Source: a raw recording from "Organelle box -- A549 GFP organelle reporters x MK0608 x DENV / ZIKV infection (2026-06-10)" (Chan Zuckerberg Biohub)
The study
Live A549 human lung adenocarcinoma cells, each well carrying one GFP organelle marker and one mCherry virus reporter, are filmed with or without dengue or Zika virus, and with MK-0608, a chemical inhibitor of viral genome replication, or its solvent DMSO.

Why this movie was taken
It is one field of many, not chosen for what it shows; fields of a well may overlap. These cells received dengue virus and 30 uM MK-0608; companion wells are dengue with DMSO and uninfected with either. Top left: GFP-SEC61B, an endoplasmic reticulum marker, as a maximum projection that may miss part of the cells' depth. Top right: label-free phase, one plane. Bottom left: mCherry pAL40, a dengue infection sensor; from general knowledge, such sensors are anchored in the endoplasmic reticulum and move to the nucleus when cut by the viral protease. Bottom right: merge, GFP green, mCherry magenta. Four frames, 0, 6, 12 and 18 h after the first; filming began an unspecified few hours after virus was added, dose not given. 0.352 µm per pixel. Gamma 0.7, fixed contrast; bright parts can saturate. No bleaching, drift or focus correction. Cells can move, divide or detach unseen between frames.

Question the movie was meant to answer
In cells given dengue virus and MK-0608, do the sensor, the SEC61B signal and the cells change over 18 h, and if so how?

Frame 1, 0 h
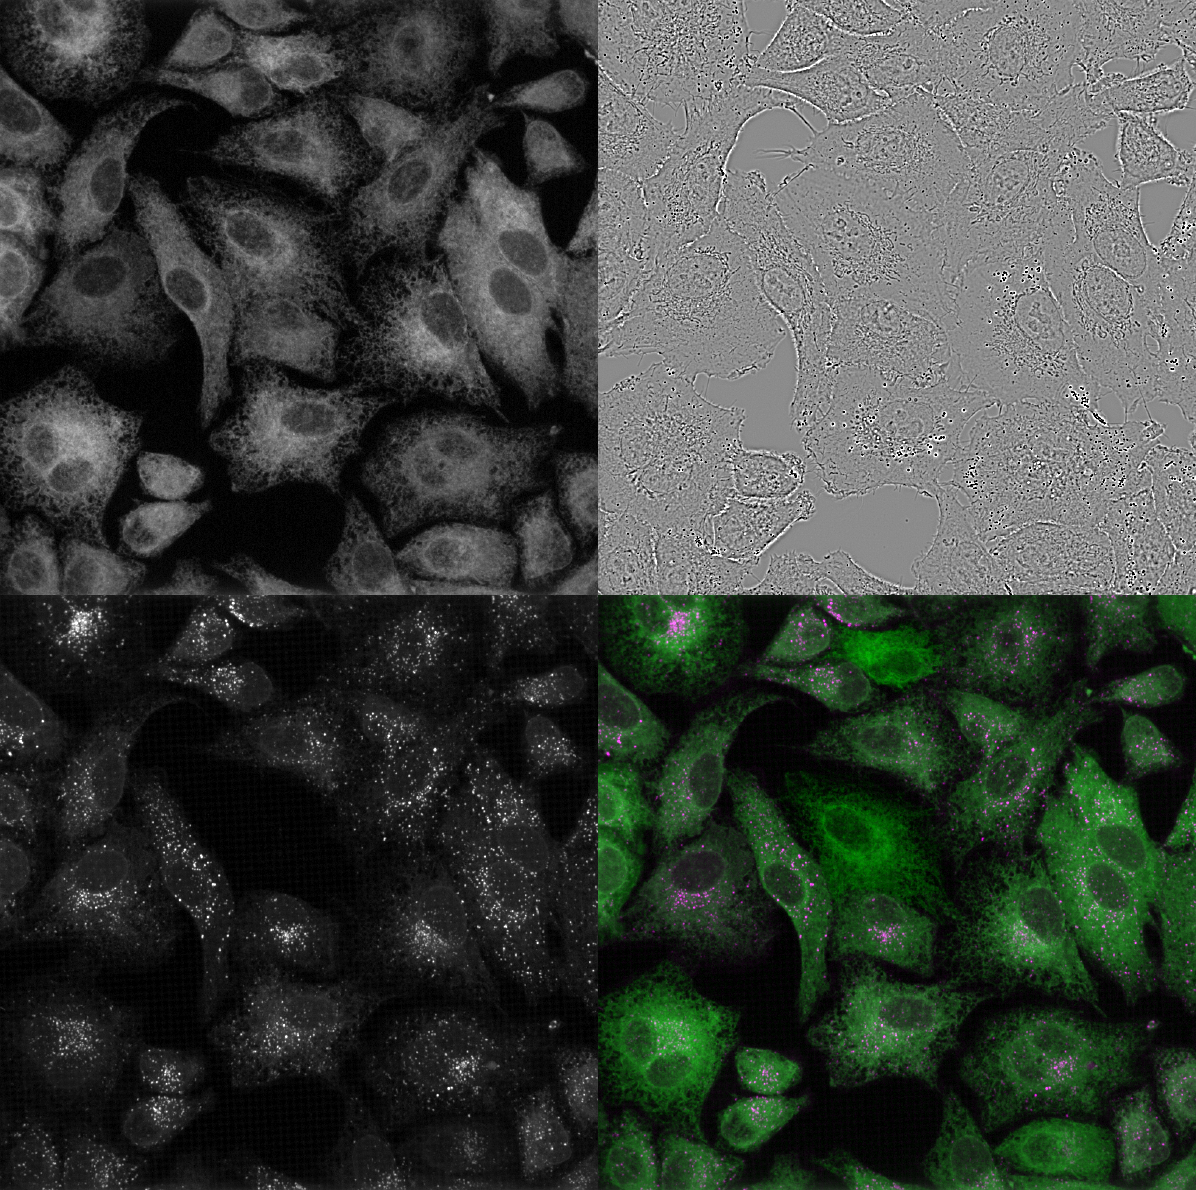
These A549 epithelial cells carry two reporters anchored in the same organelle. SEC61B belongs to the translocon, which passes new proteins into the endoplasmic reticulum (ER). Dengue uses that machinery: its RNA is translated into one polyprotein at the ER, the viral NS2B-NS3 protease helps cut it, and replication proceeds on remodelled ER membranes. The pAL40 sensor should release mCherry to the nucleus when that protease cuts it. MK-0608, a nucleoside analogue, is known to block the viral polymerase, so incoming genomes might be translated but should not be amplified, leaving little protease. The movie tests whether this keeps the sensor and ER quiet.

At this point the cells look healthy and show no clear sign of infection. They are spread and attached, with open gaps between them, and SEC61B marks a fine peripheral network, denser around the nucleus and rimming the nuclear envelope. Sensor mCherry sits in a dim cytoplasmic haze and many bright puncta, often clustered beside the nucleus; these are probably lysosomes or aggregates, since mCherry resists degradation. Some nuclei carry faint mCherry, but none stands out as strongly filled. A few cells, including a large central one, have almost no sensor and could not report infection. Early infection remains possible, as protease may not have accumulated yet.

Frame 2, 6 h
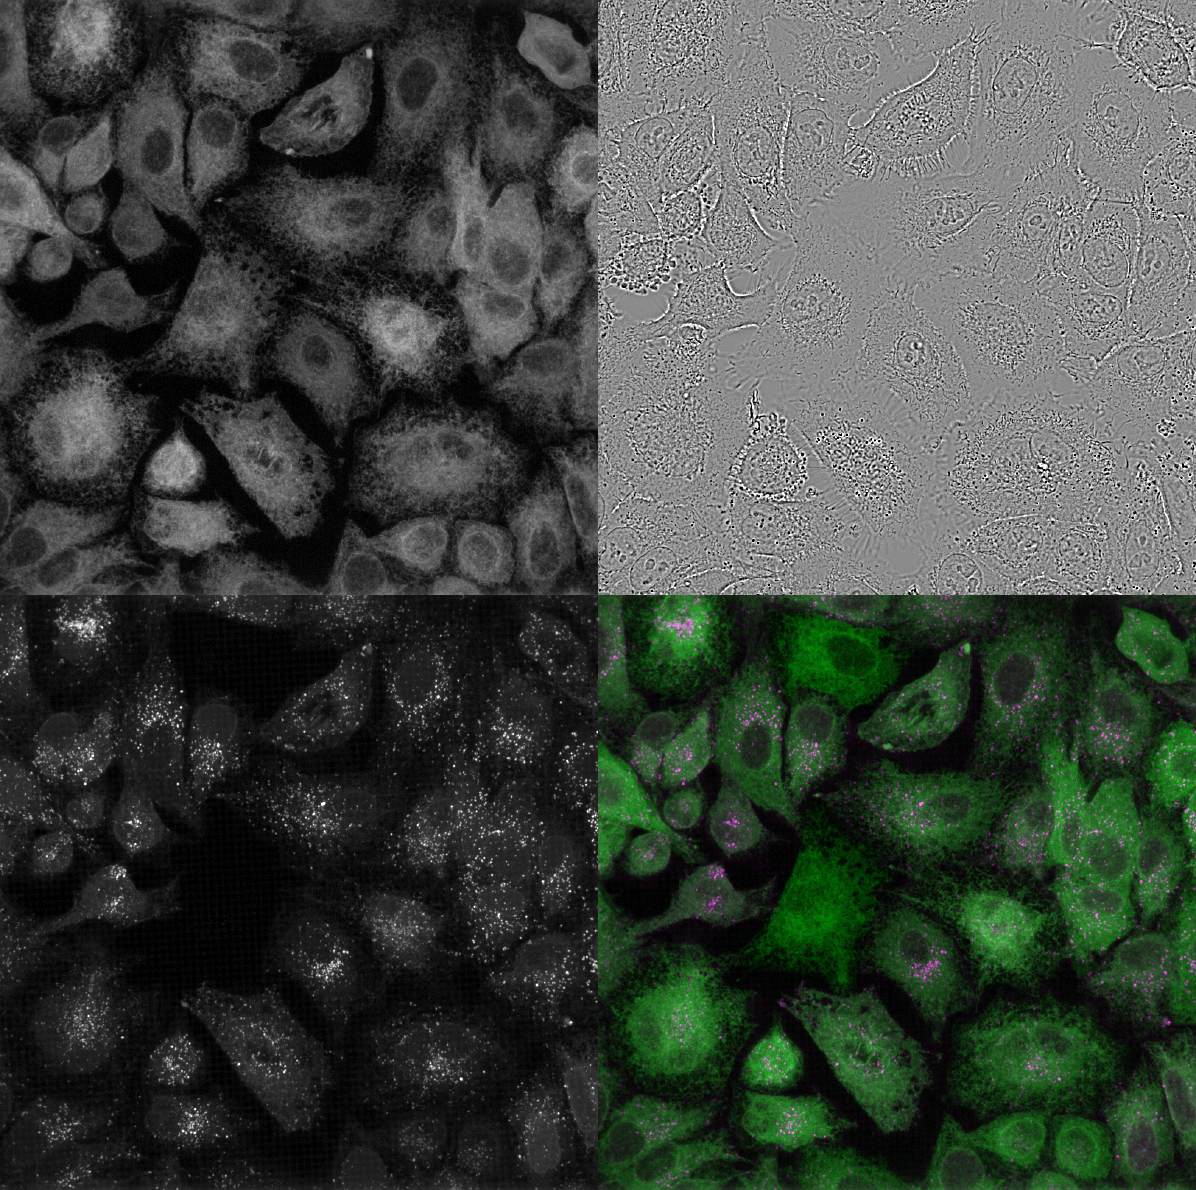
The cells keep moving, spreading and cycling, with no clear sign yet that viral protease has built up. Sensor mCherry remains in puncta and a dim cytoplasmic haze, and no nucleus is clearly filled. Nuclear mCherry may have edged up relative to the haze, from slightly below it to about equal or slightly above, but the shift is small. A companion dengue field in DMSO already has about fifteen filled nuclei by this time, so the quiet sensor here fits MK-0608 holding viral protein down, although one field per well cannot exclude uneven infection. The sensor-poor cells, including the large central one, remain uninformative.

Three cells, near the top, at the upper right and below centre, are probably in mitosis. Each has lost its rounded, ER-rimmed nucleus and has a central zone from which SEC61B is partly excluded; in two, fine SEC61B strands cross it. This is expected when the nuclear envelope breaks down and spindle and chromosomes largely exclude the ER. Fine fibres tether the upper cell's edge, suggesting that the edge has pulled in. In such cells, nuclear mCherry would mix with cytoplasm, so the sensor cannot be read normally.

Elsewhere SEC61B keeps its reticular pattern without obvious new clumps. Two small rounded neighbours at the left edge are ringed by surface blebs in phase while their ER stays smooth. They may be daughters that have just divided, since blebbing is known at mitotic exit, although stress is possible; nothing ties this to virus.

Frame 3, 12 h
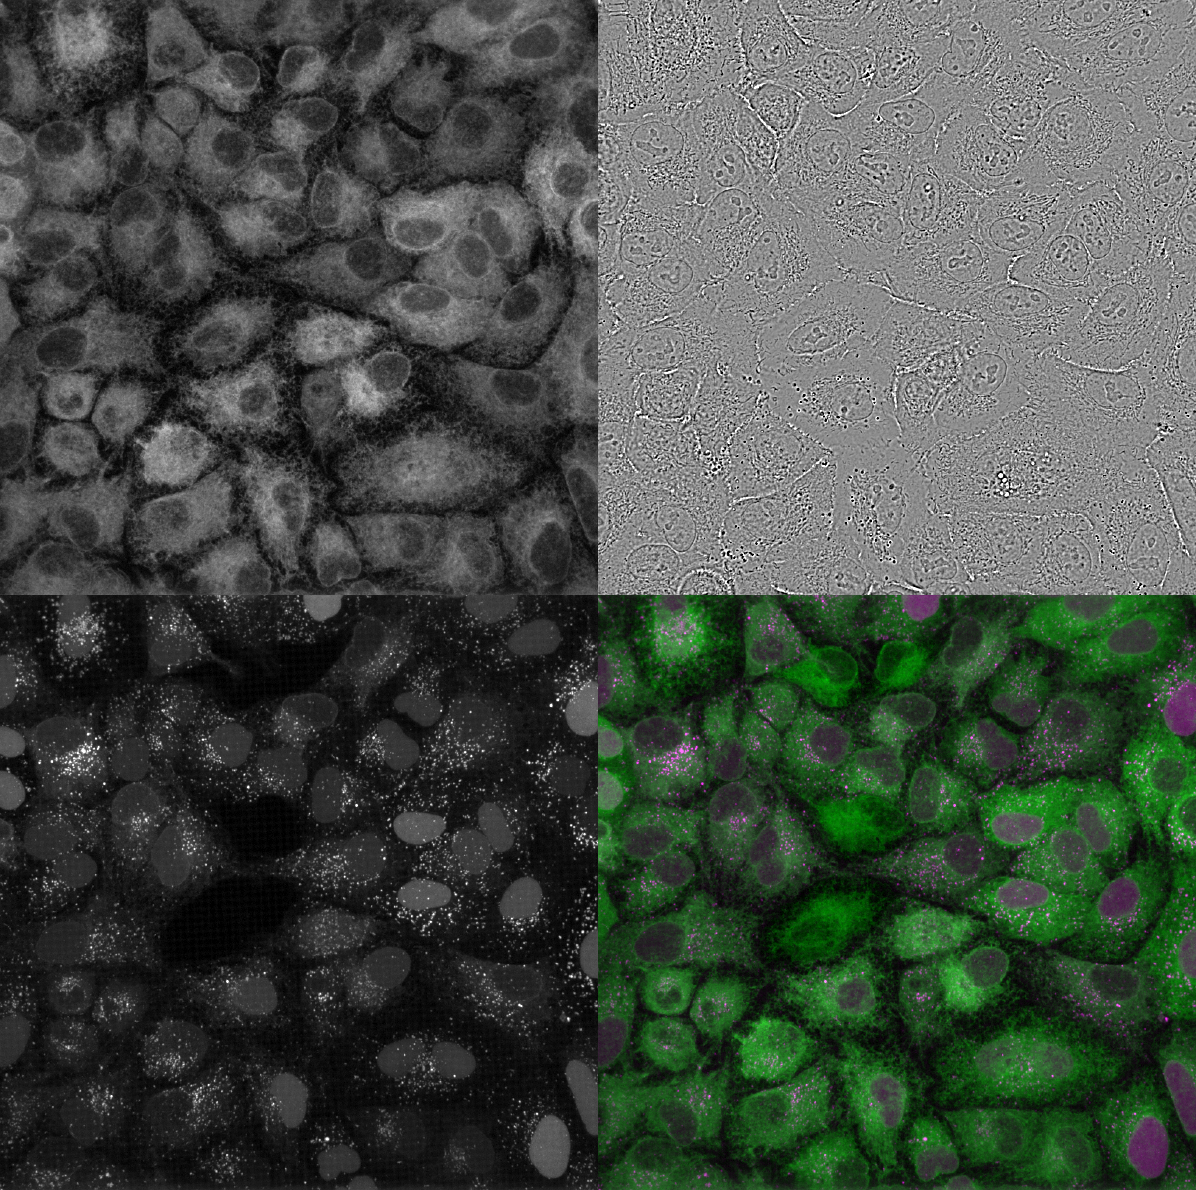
The sensor has now moved: mCherry fills about twenty nuclei, where almost none was filled at 6 h. The response is graded, with a minority bright, including several in the cluster right of centre and along the field edges, and many others moderate or dim. Viral protease is probably cutting the sensor in these cells, because companion uninfected wells, with MK-0608 or DMSO, show no such filling at the same time. MK-0608 therefore is not keeping protease low, but infection seems to lag: a dengue field in DMSO has about twice as many filled nuclei now and had already begun at 6 h. A second field of this well behaves much like this one. Replication may be only partly blocked, or translation of incoming genomes may slowly supply enough protease.

Puncta persist even beside bright nuclei and are equally plentiful in uninfected cells, so they are probably a separate pool that does not report infection. SEC61B stays reticular around most filled nuclei, with none of the dense perinuclear masses that the DMSO cells now show. The open gaps of 6 h have almost closed, as more, smaller cells crowd the field, consistent with continued division. Two sensor-poor pairs now lie near where single ones were, probably daughters, and still cannot report.

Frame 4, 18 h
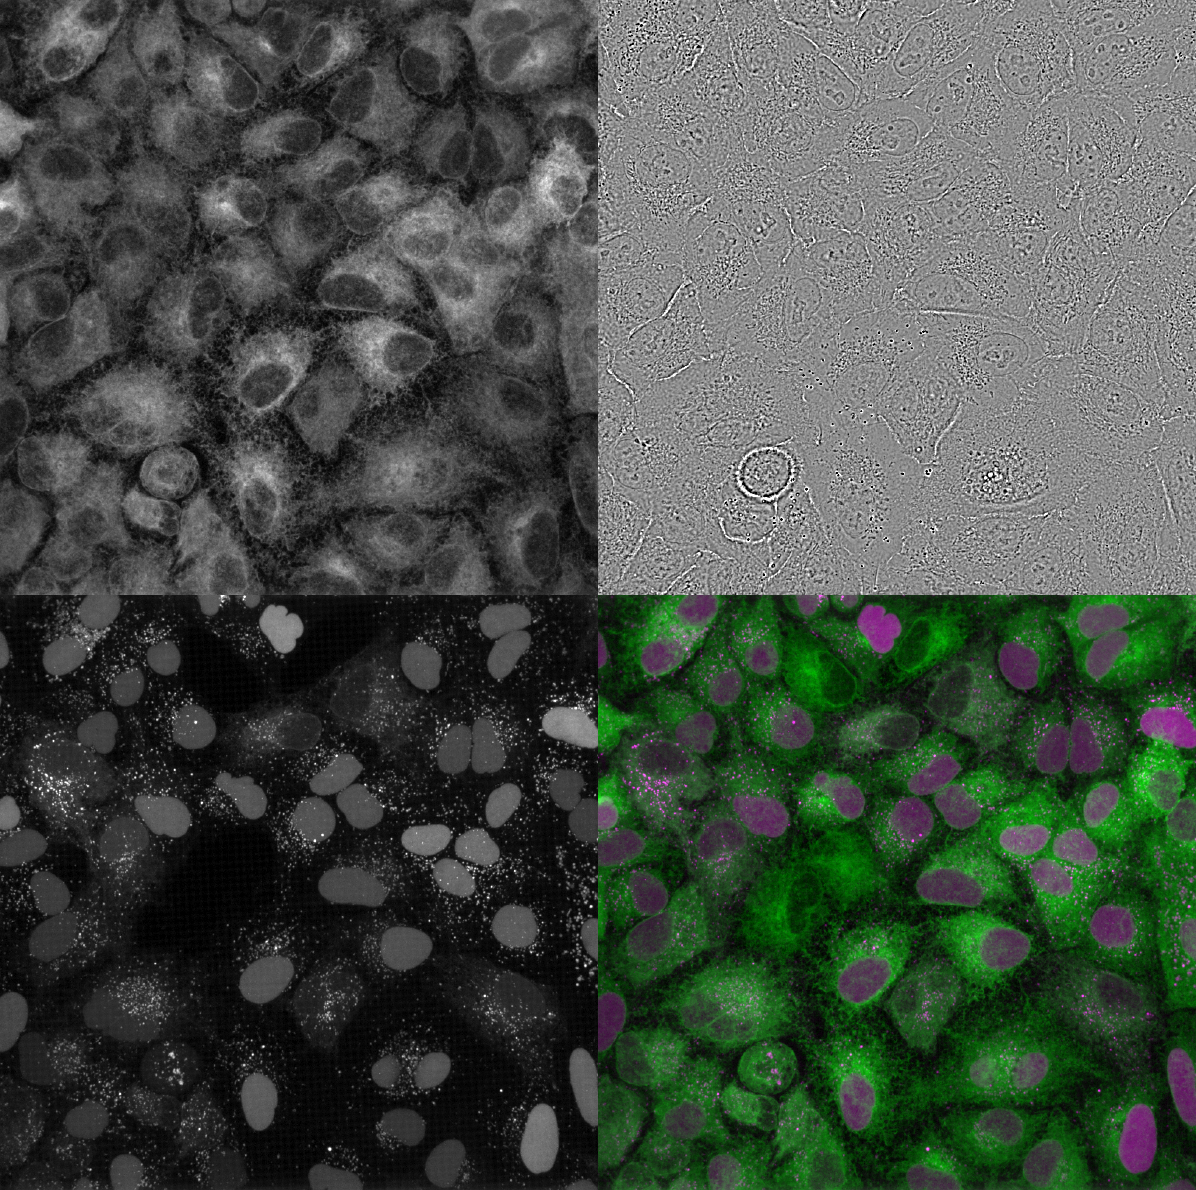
Sensor cleavage has gone much further: about forty nuclei are now filled, roughly twice as many as at 12 h, and the typical filled nucleus is brighter. Around many of them the cytoplasmic haze is fainter than at 12 h, as expected if ER-anchored sensor is being cut and its mCherry imported. A few cells still keep haze around a dim nucleus. Because uninfected wells, with drug or DMSO, keep their haze and never fill their nuclei over the same 18 h, viral protease is the likely cause and background release is not. MK-0608 has not prevented protease build-up here. It seems to have slowed it: this field now resembles a dengue field in DMSO about 6 h earlier.

The ER has not clearly been remodelled. In several cells with filled nuclei SEC61B is denser on one side of the nucleus, sometimes where the nucleus is indented, more than at 12 h. But equally crowded uninfected cells, many with nuclei set to one side, show about the same imbalance. Dengue cells in DMSO instead carry dense, compact perinuclear SEC61B masses, like the perinuclear replication compartments described for flaviviruses [PMC10754076]. Here protease activity has spread without that level of ER reorganisation, consistent with limited replication.

One rounded cell, about 20 µm across, with dispersed mCherry and a few bright clumps is probably in mitosis, though dying remains possible. There is no widespread cell loss.

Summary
Dengue RNA is translated at the ER, where the viral protease helps cut the polyprotein. A protease that also cuts the ER-anchored sensor should send mCherry into the nucleus, while MK-0608 should block genome amplification and keep protease low. At 0 and 6 h, A549 cells kept the sensor in puncta and a dim cytoplasmic haze, with almost no filled nuclei. By 12 h about twenty nuclei were filled to very different levels, and by 18 h about forty, often with little haze left around them. Uninfected fields never did this. A dengue field in DMSO did it earlier, with about fifteen filled nuclei at 6 h and over forty at 12 h. The order fits delayed, progressive cleavage by viral protease, with cells starting at different times or running at different rates. SEC61B kept its peripheral network; its one-sided perinuclear enrichment at 18 h was no stronger than in crowded uninfected cells, whereas DMSO cells built dense perinuclear ER masses. Cells went on dividing or moving in: three probable mitoses appeared at 6 h, and by 12 h smaller cells had closed almost all the gaps. No widespread death was visible.

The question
Largely answered for the sensor. Nuclear mCherry is faint at 0 and 6 h, graded at 12 h and widespread at 18 h, and the uninfected wells make viral protease the likeliest cause. MK-0608 did not keep the sensor quiet, but cleavage ran about 6 h behind the DMSO field. A second field of the same well shows similar timing. With one DMSO field and one treated well compared, uneven infection or density could contribute to the delay. SEC61B does not change beyond what uninfected cells show, and the strong ER condensation seen in DMSO is absent by 18 h. Cells become more numerous and mostly stay attached. The compound inhibits several flaviviruses with half-maximal doses of about 5 to 15 µM [PMC4862633], so 30 µM might be expected to suppress more strongly; virus dose, drug timing or drug activation in A549 cells could explain the escape. Sensor-poor cells report nothing.

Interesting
First, neighbouring cells right of centre have similarly bright nuclei at 12 h and a bright group persists there at 18 h. They could be sisters that inherited infection, or cells infected together locally. I am unsure, as chance or similar sensor expression could do this. Frequent imaging with lineage tracking, then staining for viral RNA, would test it.

Second, protease activity and ER reorganisation come apart. Treated cells at 18 h have about as many filled nuclei as DMSO cells at 12 h, yet lack their dense perinuclear ER. The sensor may need only a little protease, whereas ER masses may need amplified genomes and much more viral protein; or the ER change may simply lag. In other cells a similar sensor's nuclear signal rose together with perinuclear ER signal [PMC9640912]. Confidence is moderate. Longer filming, with NS3 and double-stranded RNA staining, would test it.

Third, mCherry puncta persist beside filled nuclei and are as plentiful in uninfected cells, so they do not report infection. They may be lysosomal mCherry, which is known to keep fluorescing there [PMC3931630]. Their number falls only slightly from 12 to 18 h here, so any loss of supply as sensor is cut is uncertain. A lysosome dye, a cleavage-resistant sensor and z-stacks would test it.

